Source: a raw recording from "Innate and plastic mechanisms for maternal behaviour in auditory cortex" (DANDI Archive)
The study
Pups away from the nest emit ultrasonic distress calls, and virgin female mice can come to retrieve them while co-housed with a mother and litter. The authors imaged calcium in excitatory or inhibitory neurons of female auditory cortex during pure tones, pup calls and calls morphed to be faster or slower, to ask how much sensitivity to pup calls is innate and how experience with pups and oxytocin shape it.

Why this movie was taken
It belongs to the set from virgins (C57BL/6) co-housed while slowed pup calls were played; this female was imaged after she had begun to retrieve. Tempo-morphed pup calls (changed interval between syllables) were played during the recording, but sound times are not stored. One grey panel shows a calcium indicator (type not recorded) in excitatory neurons in vivo; a cell brightens as calcium rises with firing. The clip is an excerpt (raw frames 782-1015 of 1220), 232 frames about 0.26 s apart, 0-59.14 s. A 3-frame running mean (0.8 s) and slight smoothing blur fast events. Contrast is fixed, gamma 0.7. Motion and bleaching are uncorrected, so shifts of the picture may occur. Scale not recorded; the picture may be rotated or mirrored.

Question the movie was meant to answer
Do excitatory neurons in this field change their calcium signal while morphed calls are played, and if so which cells, when and how strongly?

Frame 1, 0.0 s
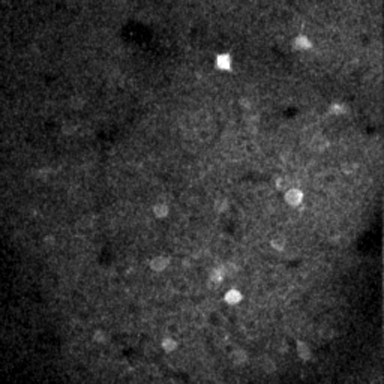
These excitatory neurons of auditory cortex, probably pyramidal cells of the superficial layers, receive sound-driven input from thalamus and neighbouring cortex, while local inhibitory cells, not identifiable here, limit their firing. Each spike opens voltage-gated calcium channels, and the indicator binds the calcium that enters; calcium is then pumped out over a fraction of a second to seconds, so a burst appears as a fast rise and slower decay. In other recordings auditory cortex answers sound sparsely, with few cells firing to any one call. This female has begun to retrieve, and the experiment asks whether her neurons respond to calls whose syllable interval has been altered.

At this moment most of the population seems quiet: a dozen or so cell bodies stand out from a dim haze of neuropil, the mesh of fine dendrites and axons, and the dark gaps are probably blood vessels. Several somata are faint, some ring-like because the indicator is largely kept out of the nucleus, as expected at rest. One angular soma and a few rounder ones are much brighter. They may be firing, but strong expression or indicator filling the nucleus of an unhealthy cell would look the same, and only changes over time can separate these.

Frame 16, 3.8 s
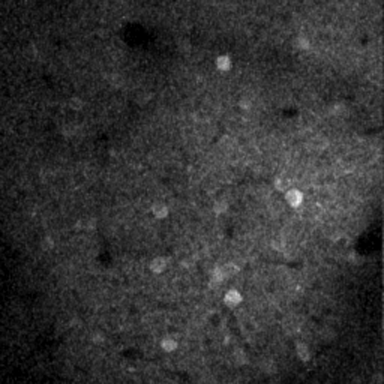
Four neurons are probably coming down from bursts that ended before or near the start of the clip. The angular soma fades to less than half its opening brightness, with most of the loss in the first two seconds, and two somata on the same side of the field fade with it, one almost into the neuropil. The soma beside the diffuse cell also loses about a third, less smoothly. This fits calcium being pumped out and leaving the indicator after firing has stopped or slowed. It also largely settles the earlier doubt about the angular cell: its brightness was mostly activity, though it still glows above its neighbours.

The round soma beside a fainter ring-like cell hardly changes, so its brightness may be expression or steady firing. Because it and the neuropil hold steady, neither bleaching nor a general focus shift is likely to explain the fading. The shared decline could follow one common input, perhaps a call, but spontaneous firing would look the same. No soma clearly starts a new rise.

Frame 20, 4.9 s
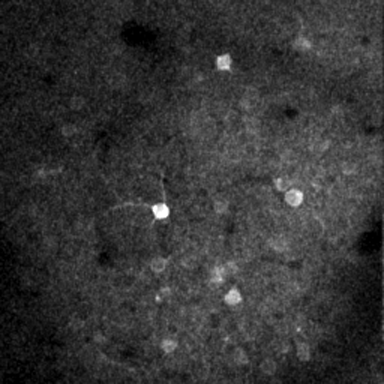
One excitatory neuron now probably fires a strong burst. The soma left of centre, a dim ring at 3.8 s, begins to rise just after 4 s and is about four times brighter by 4.9 s. Averaging over frames could stretch an abrupt start into this ramp. Two of its dendrites, invisible before, light up along their length. In other pyramidal cells, spikes travel back into the dendrites and open calcium channels there, which would fit.

The neuron is the strongest responder but not the only one. The angular soma, which had been fading, brightens again by about half between 3.6 and 4.6 s and is already falling at 4.9 s, as a few spikes would produce. The soma near the upper edge rises by about a third, and the neuropil starts to brighten faintly. A shared input may therefore have reached several cells within about a second and driven one of them hard. A call could supply it, but spontaneous network activity remains possible.

The steady round soma stays level, so a shift in depth or a general brightening would hardly explain rises of such different size.

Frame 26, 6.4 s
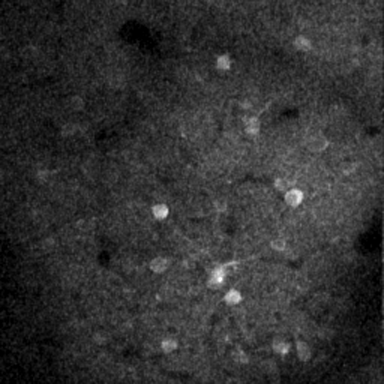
The activity that began with the left-of-centre neuron now spreads to several others, while that neuron clears its calcium: its soma stops brightening by about 5.1 s and has dimmed clearly by 6.4 s. Its dendrites fade from view sooner. In cortical neurons imaged elsewhere, calcium signals also rise and fall faster in dendrites than in the soma (PMC6974354).

The diffuse neuron beside a steady bright soma probably fires next. From about 5 s its soma brightens, and processes extending to either side light up, strongest around 5.4–5.6 s. They then dim while the soma stays bright. At the same moment a soma near the field edge rises more than threefold and lights a bent dendrite, and the small far-left soma with its neurite brightens too. The neuropil peaks about a seventh above its earlier level at 5.4 s. Together these point to a brief input shared by much of the local network, perhaps a call, although a spontaneous event would look alike. It corrects any impression of one cell firing alone.

A cell beside a small dark vessel, hidden before, emerges from about 5.6 s with one process. A slight depth change could help reveal it, but its timing fits the same wave of firing.

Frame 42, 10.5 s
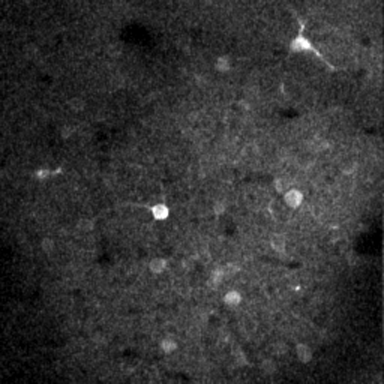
Three well-separated excitatory neurons now probably fire within the same second, after several quieter seconds in which the diffuse neuron cleared its calcium: its process is gone by about 7.7 s, and its soma fades to a soft patch. Between 9.7 and 10.5 s, a faint soma near the upper edge becomes one of the brightest and lights up two dendrites. The round left-of-centre soma, the same cell that burst near 4.9 s, had already doubled in brightness briefly at 8.4–8.7 s; it now rises again and shows a thin process. A small soma farther left brightens with its neurite.

The steady round soma and the neuropil barely change, so a few cells are responding, not the whole field. A shared input, perhaps a call, could recruit them together, but spontaneous activity would look the same. The left-of-centre and far-left cells were also active together near 5 s, whereas the upper cell then rose only slightly.

The cell beside the small vessel peaks near 7.4 s and sinks back to the neuropil by about 8.5 s, a time course that calcium clearance explains. Thin processes beside the steady soma appear at 8.4 and again at 10.5 s, probably fine branches of cells outside the plane.

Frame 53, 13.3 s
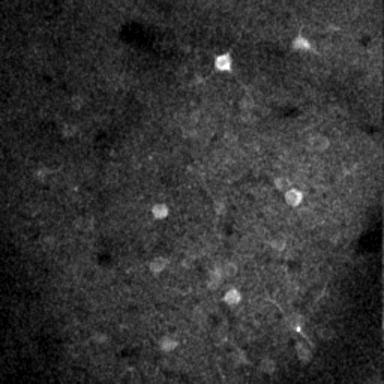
The three neurons that fired together are now clearing calcium, and at the end of the interval the angular neuron that was bright at the start probably bursts again. The round soma left of centre stays very bright with its thin processes until 11.0 s. By 11.5 s the processes are lost while the soma fades gradually, the same order as in earlier bursts. The small far-left soma drops back toward neuropil level by 11.5–12 s. The upper neuron dims too, but brightens slightly with its dendrites at 12.8 s, perhaps from a few more spikes.

The angular soma holds steady and dim through 12.8 s, then becomes one of the brightest by 13.3 s, about three times its resting level, with a darker nucleus and faint dendrites. Its body was already in view, so calcium entry explains the jump better than movement. A thin process with a bright spot in the lower field brightens within the same half second, perhaps a dendrite of a cell outside the plane that shares its input. Activity thus moves to a different cell about three seconds later; whether a new call drove it is unknown.

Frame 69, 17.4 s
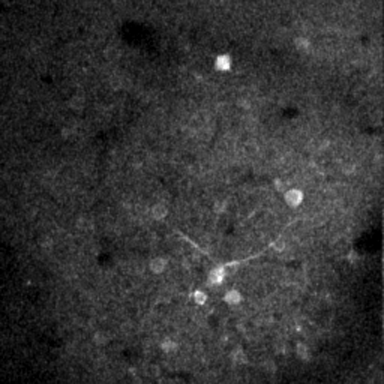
Two neighbouring excitatory neurons probably fire together at the end of this interval, after several seconds of mostly clearing calcium. The diffuse cell, the one that burst near 5.4 s, stays weak until 16.6 s. By 17.4 s its soma is bright and two long dendrites light up, one traceable well past its neighbours. A small ring-shaped soma beside it, barely detectable before, brightens about fourfold at the same time. The adjacent steady soma dims slightly, so neither a depth shift nor a general brightening explains both rises. Shared input is plausible, whether from a call or spontaneous.

The angular cell that burst at 13.3 s keeps rising to about 14 s, its nucleus no longer dark. It dims by 15.4–16.1 s, then brightens again from 16.4 s, suggesting a second volley. Between these, the cell beside the small vessel fires a short burst: its tapering dendrite lights by 15.1–15.4 s, its soma more than doubles by 15.6 s, and both are nearly gone by 16.6 s. It was last active about ten seconds earlier. The upper neuron and the round left-of-centre soma decline gradually, the latter back to a resting ring, as calcium clearance predicts.

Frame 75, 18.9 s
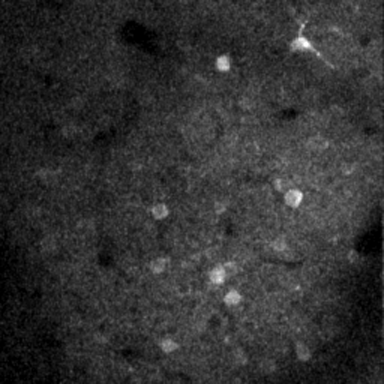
The excitatory neuron near the upper edge probably starts a new burst, while the pair active at 17.4 s clears its calcium. Dim until 18.2 s, its soma begins to brighten at 18.4 s and is among the brightest by 18.9 s, with two dendrites lit. It is probably the cell that burst near 10.5 s, so the same neuron can be recruited repeatedly. The round left-of-centre soma, its partner then, also rises modestly by 18.9 s. That pairing hints at shared input, perhaps a repeated call. However, a thin dark vessel outline appears from 18.4 s, so a recurring depth shift could contribute, especially to the weaker rise.

In the diffuse cell, the distal dendrites fade by about 18.2–18.4 s, while the proximal stretch and soma dim more slowly, the order seen in earlier bursts. Its small ring-shaped neighbour is nearly gone by 18.2 s, which suggests either a brief response or movement out of focus. The angular soma dims gradually, and the steady round soma barely changes.

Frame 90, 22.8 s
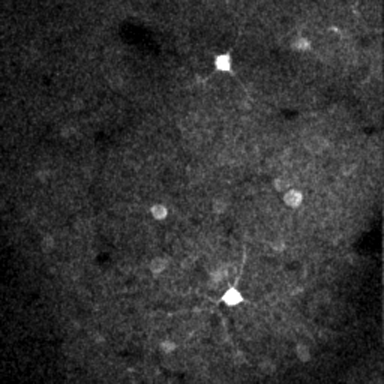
Two widely separated excitatory neurons now probably fire strong bursts within half a second of each other: first the soma beside the diffuse cell, from about 22.0 s, then the angular, square-bodied soma near the upper neuron, the cell that burst at 13.3 s, from about 22.4 s. Both are only moderately bright at 22.0 s, but by 22.8 s their nuclei and cytoplasm are uniformly bright and several dendrites are lit. The first looked steady beside the diffuse cell in earlier notes, so that steadiness was not simply fixed expression in an unresponsive cell. Both bodies were already in focus and the steady round soma does not change, so calcium entry is the better explanation. Shared input, from a call or spontaneous, is plausible.

Earlier, the round left-of-centre neuron builds to a clear burst by 19.5–20.0 s, its cytoplasm bright around a darker nucleus and its processes lit. It follows the upper neuron by about half a second, which strengthens their pairing. Both then clear calcium, and the left-of-centre cell begins to rise again at 22.8 s.

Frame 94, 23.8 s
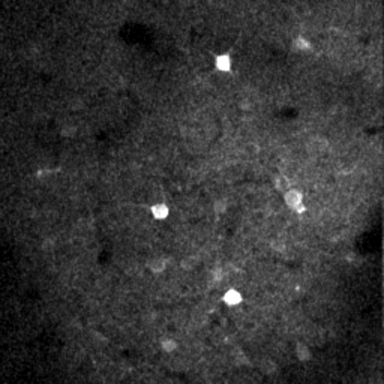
The round left-of-centre neuron now probably fires a burst of its own, about half a second after the two strongly active cells. Its soma rises by 23.0 s, with a process to one side already lit, and by 23.8 s its darker nucleus has nearly filled in. Its body was in focus throughout, so calcium entry explains this better than a depth shift. Three cells have thus started within less than a second, which would fit one shared input. The dimmer soma near the upper edge, probably its earlier partner, changes little, which weakens my pairing of the two.

The neuron beside the diffuse cell has probably passed its peak input: its dendrites are mostly lost by 23.3 s, while its soma and the square-bodied one stay too bright to show early decay.

From 23.6 s the far-left cell's neurite brightens, and a small body against the steady round soma nearly triples in brightness by 23.8 s. The round soma and the resting rings nearby keep their shapes, so firing in the small body is likelier than a change of depth.

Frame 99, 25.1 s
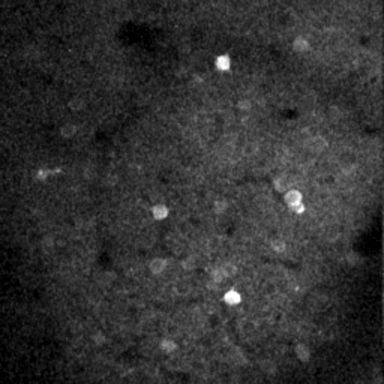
The three strongly active neurons are now clearing calcium, and no new soma clearly starts a burst. The round left-of-centre neuron falls fastest: its side process is lost by about 24.3 s, and by 25.1 s its soma is only moderately bright, again with a rim brighter than its centre. The square-bodied neuron loses its dendrites too, but its soma and that of the cell beside the diffuse neuron dim visibly only near 25.1 s. These two probably took in more calcium or fired longer, and display saturation hides their first decline.

The far-left cell and its neurite keep brightening until about 24.8 s, and the small body against the steady round soma peaks near 24.5 s before it starts to fade, so both probably fired slightly later than the others and had calcium still entering. The soma near the upper edge sinks from a bright patch to a dim disc. Because the cells decline at different rates, calcium clearance explains the fading better than a common loss of focus.

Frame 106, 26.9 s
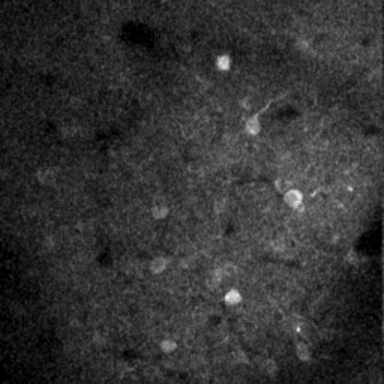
The excitatory neuron beside the small vessel probably fires another burst while the earlier active cells keep clearing calcium. Its soma is indistinguishable from the neuropil at 25.6 s but visible by 26.1 s, together with one long, tapering dendrite, and by 26.9 s it is nearly three times its resting level. The dendrite is clearest near 26.4 s and fades slightly as the soma brightens further, which fits faster clearance in the dendrite. The same cell, with the same dendrite, was active from about 5.6 and 15.4 s. Intervals of about ten to eleven seconds suggest a recurring drive, perhaps the played calls, though three events are few. The vessel beside it varies no more than at other times, so movement into focus is an unlikely cause.

The square-bodied neuron and the one beside the diffuse cell now dim steadily, and the left-of-centre cell returns to near rest. The far-left neurite and the small body against the steady round soma fade mostly by 26.1 s, as clearance predicts. Small bright spots appear beyond the steady soma by 26.6 s, perhaps thin branches of a neuron outside the plane that shares this input.

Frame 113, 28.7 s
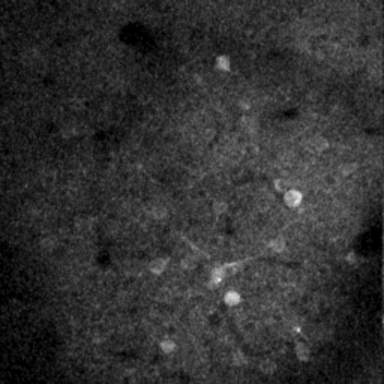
The diffuse excitatory neuron probably starts another burst after about ten seconds of near-rest. Still a dim patch at 28.2 s, it lights up by 28.4 s and brightens further by 28.7 s, with one dendrite on each side of the soma, as spikes travelling back from the soma would produce. This resembles its bursts near 5.4 and 17.4 s. The roughly 11–12 s spacing could reflect a repeating call, but three events without sound times cannot exclude spontaneous firing. Its small ring-shaped neighbour does not clearly brighten this time, so their pairing is not fixed.

The cell beside the small vessel loses its dendrite by about 27.6 s and its soma nearly vanishes by 28.4 s. This repeats the decline seen after its earlier bursts, so calcium clearance is the likely cause. The bright spots beyond the steady round soma disappear with it, which keeps open a common input to both. The square-bodied neuron and the one beside the diffuse cell keep dimming slowly. The steady round soma barely changes, which argues against a general brightening.

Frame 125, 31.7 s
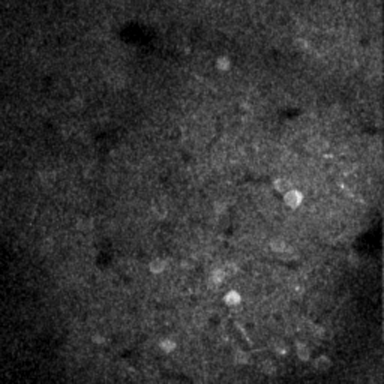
The diffuse neuron clears calcium from its latest burst, and at the very end of the interval another excitatory neuron, a soma near the field edge, probably starts to fire. The diffuse cell's long dendrites fade first: one is already faint at 29.2 s, and both are largely gone by 29.7 s. The soma and its proximal stretch dim more slowly, returning to a soft patch by about 30.7 s. This repeats the order of its earlier bursts and suggests one brief volley rather than sustained firing. The square-bodied neuron also keeps fading, but the one beside the diffuse cell now holds nearly steady, perhaps at a high resting brightness or through continued low firing.

From about 31.5 s the edge soma brightens, and by 31.7 s it is roughly twice its resting level, with the same bent dendrite it showed near 5.4 s. The neuropil rises by about a tenth, and bright spots appear beyond the steady round soma. As near 5.4 s, the cell fires while the surrounding mesh brightens, which suggests that a shared input has arrived; a small depth change cannot be excluded but would hardly light one soma and its own dendrite together.

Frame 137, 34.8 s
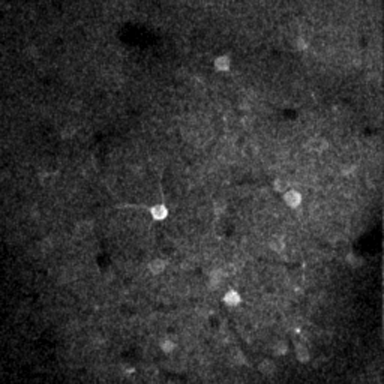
The round left-of-centre excitatory neuron very probably fires a strong burst at the end of this interval. It brightens modestly from 32.8 s, sinks back by 34.3 s, then by 34.8 s becomes the brightest cell in view, with a darker nucleus and two lit dendrites. Its soma was already in focus, so calcium entry explains the jump better than movement. The square-bodied neuron and the one beside the diffuse cell begin to rise at 34.8 s, while the steady round soma stays level, which argues against a general brightening. These three were also active within about a second near 23 s, so they may share an input that returns, perhaps a repeated call, but the left-of-centre burst near 19.5 s does not fit a simple 11–12 s rhythm.

Earlier, the edge soma completes its burst: it reaches about four times its resting level at 32.5 s, and its bent dendrite fades by about 33.3 s while the soma dims more slowly. The upper-edge neuron then doubles in brightness at 32.8–33.3 s with short processes, together with the left-of-centre cell's small rise. A small bright body near the lower edge flares briefly at 34.0 s, perhaps one more cell crossed by the plane.

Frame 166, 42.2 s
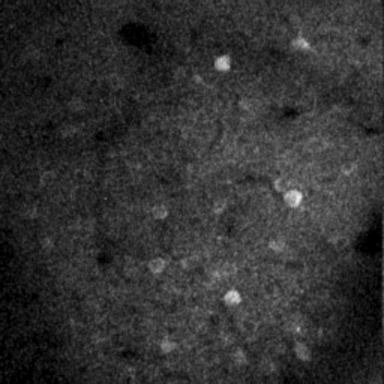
Three excitatory neurons probably fire within about half a second: the left-of-centre cell first, then the square-bodied neuron and the neuron beside the diffuse cell. At 34.8 s the latter two are only starting to rise; by 35.3 s the square soma is close to display saturation with short dendrites at its corners, and the other is about half again as bright as at rest. The same three cells fired together near 23 s, so they probably share a recurring input, although the left-of-centre cell came last then and leads now.

Their calcium then falls at different rates. The cell beside the diffuse neuron loses half its rise within about a second. The left-of-centre neuron loses its dendrites by 36.1 s, flickers up slightly near 37.6 s and returns to a faint ring by about 41 s. The square soma stays near saturation through about 38.4 s, with a second rise near 37.5 s, so it probably kept firing; it then dims to 42.2 s.

The cell beside the small vessel brightens again with its dendrite from about 36.4 s, weakly, some ten seconds after its last burst. By 41.0–41.5 s the upper-edge neuron more than doubles in brightness with short processes, and the cell beside the diffuse neuron rises slightly with it.

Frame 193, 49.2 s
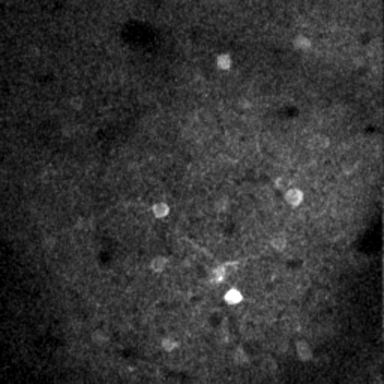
Several excitatory neurons probably fire in succession rather than as one group. By 45.6 s the neuron beside the diffuse cell jumps from moderate brightness toward display saturation with thin dendrites lit, while the neuron near the upper edge, already rising, brightens with its own dendrites, so the two may share an input. Half a second later the cell beside the small vessel lights its tapering dendrite and more than doubles by 46.3 s, about ten seconds after its last rise, and a fine process close to the upper neuron flares at 47 s. The upper cell has faded by 49.2 s. The other stays near saturation and even brightens slightly again after 48.4 s, so it probably continues to fire.

The diffuse neuron then bursts by 48.1 s, lighting two long dendrites, and the square-bodied cell rises modestly with it; by 49.2 s the distal dendrites fade while the diffuse soma stays bright, again the faster dendritic clearance. The round left-of-centre neuron follows, a faint ring at 48.1 s and brighter with a thin process at 49.2 s.

The diffuse cell stayed at rest for about 19 s since its last burst, so my suggested 11–12 s rhythm does not hold for it.

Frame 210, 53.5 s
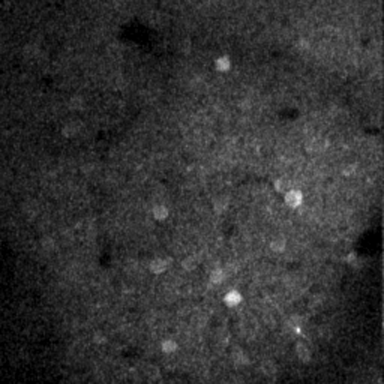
The excitatory neurons that fired in succession are now clearing calcium, after the round left-of-centre cell completes its burst. Its soma peaks by 49.9 s, with a second thin process lit, but both processes are lost by 50.7 s and the soma sinks to a dim disc by 53.5 s. The square-bodied cell rises by about a third with it near 50 s, then holds until 52 s, probably a few spikes rather than a full burst. The diffuse neuron's long dendrites are also gone by 50.7 s, leaving a soft patch. The cell beside it stays near saturation until about 52 s, then dims clearly, consistent with a larger calcium load or longer firing than in its neighbours. The steady round soma does not fade with them, so bleaching cannot explain the decline.

At 53.5 s a bright spot with a thin process stands out next to an oval soma in the lower field, probably a dendrite crossing the plane. It rose weakly near 51 s, sank by 52.0 s and now doubles within about 1.5 s. It is in the same place as the spot that flared at 13.3 s, and the oval soma beside it does not brighten, so calcium entry into that process is likely, though a small depth change may add to it.

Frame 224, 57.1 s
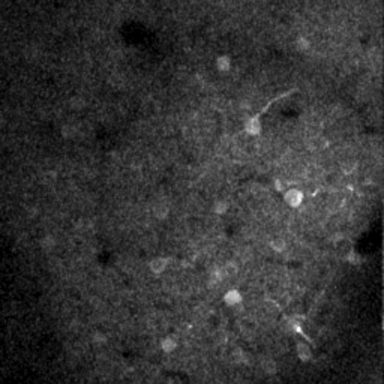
Two excitatory neurons probably fire about three seconds apart. The neuron near the upper edge, dim at 53.5 s, lights its soma and two dendrites by 54.0 s. Its processes shorten by 54.8 s and are gone by 55.3 s, while the soma sinks to a faint patch by 56.6 s, again clearing more slowly than its dendrites.

The cell beside the small vessel, barely visible at 56.6 s, then appears at 57.1 s with a darker nucleus and one long, tapering dendrite. The same cell rose near 5.6, 15.4, 26.1, 36.4 and 46.1 s, so its bursts recur every ten to eleven seconds throughout the clip. Spontaneous firing would rarely be so regular. A stimulus that repeats at this interval, probably the played calls, is the simplest explanation, although the sound times are not stored. The bright spots beyond the steady round soma return with it, as they did near 26 s, and are probably branches of a cell driven by the same input.

The lower-field process is brightest at 54.0 and again at 57.1 s, weaker between them, which suggests repeated dendritic calcium entry, though movement may contribute. Meanwhile the square-bodied neuron dims and the left-of-centre cell returns to a faint ring.

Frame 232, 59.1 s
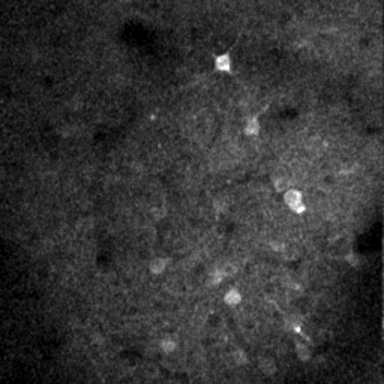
The square-bodied excitatory neuron probably starts a new burst as the clip ends. Its soma stays dim through 58.4 s, brightens by 58.9 s and is the brightest larger soma by 59.1 s, with short dendrite stubs at its corners. It was already in focus and no other large soma shows a comparable rise, so calcium entry is the best explanation; the peak is not recorded.

The cell beside the small vessel reaches its brightest near 57.9 s, the strongest of its bursts, then clears calcium: its dendrite shortens from the far end to a stub by 58.9 s as the soma dims. The vessel stays similar, which supports real firing.

The small body against the steady round soma more than doubles within half a second and is intensely bright by 58.4 s, while the spots beyond that soma vanish. The round soma itself keeps its shape and place, so the small body is probably another cell or a thick dendrite that fires, rather than something a depth shift exposed. It also accompanied the square cell's activity near 23 s, but the order is now reversed, so a fixed link is doubtful.

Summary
Excitatory neurons of auditory cortex collect sound-driven and local input; their spikes let calcium in, and slower clearance leaves a fading signal. Here a small set fired probable bursts, repeatedly and in changing combinations, while most cells stayed dim. The angular, square-bodied neuron was bright at 0 s and burst near 13.3, 22.5, 35.1 and 59 s, with smaller rises between. The round left-of-centre neuron burst near 4.5, 8.5, 10.5, 19.5, 23, 34.8 and 49.4 s, and the upper-edge neuron near 10.2, 18.9, 45.3 and 54 s, more weakly near 33 and 41 s. The diffuse neuron burst near 5.1, 17.2, 28.7 and 48.1 s, its bright neighbour near 22.3, 35.1 and 45.6 s, and an edge soma near 5.1 and 32 s, when the neuropil also rose. The cell beside the small vessel fired every ten to eleven seconds from 5.6 s on. Dendrites lit with somata and usually faded first, as expected of spikes spreading back into thin branches. The steady round soma changed little, arguing against bleaching. The picture shifts sideways very little, and depth movement, though not excluded, explains little of these rises.

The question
The movie answers this partly. Several excitatory neurons clearly changed their calcium signal, from slight rises to display saturation, so amplitudes can be ranked only roughly. Bursts rose within about a second and faded over one to several seconds. The best candidate for a sound response is not a brightest cell but the one beside the small vessel. It rose near 5.6, 15.4, 26.1, 36.4, 46.1 and 57.1 s, about two to four times its resting level. Two other recordings of this field, one with morphed and one with prototypical calls, show the same cell on the same cycle of 40 imaging frames (about 10.2 s), in 16 of 18 cycles over the three; the movement of the picture does not follow that cycle. The stimulus probably repeats with this period, but sound times are not stored, so no response can be tied to a tempo. No other soma followed the cycle consistently in all three recordings. The diffuse cell tended to fire at a similar point of the cycle here but not reliably in the other two, so its bursts, like those of the brightest cells, may be spontaneous or selective for some calls.

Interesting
One modest neuron is regular while its brighter neighbours are not. I am fairly sure of the regularity and less sure that pup calls cause it. Its bursts differ in size, perhaps with tempo. Playback with recorded sound times, randomised tempos and silent trials would test this.

Calcium stays high for different times, even in one cell. The diffuse cell's neighbour lost half its rise within a second after 35.3 s but stayed near saturation for about seven seconds after 45.6 s. Longer firing is therefore a likelier cause than a fixed difference in buffering or indicator. Targeted electrical recording with simultaneous imaging would show it.

Cells start together more often than independent timing predicts, as near 5, 10, 22.5 and 35 s, yet partners and order change. The square-bodied cell led the left-of-centre cell near 22.5 s and followed it near 35 s. Shared input that recruits cells flexibly is plausible. Many repeats aligned to sound, compared with silence, would separate stimulus drive from network events.

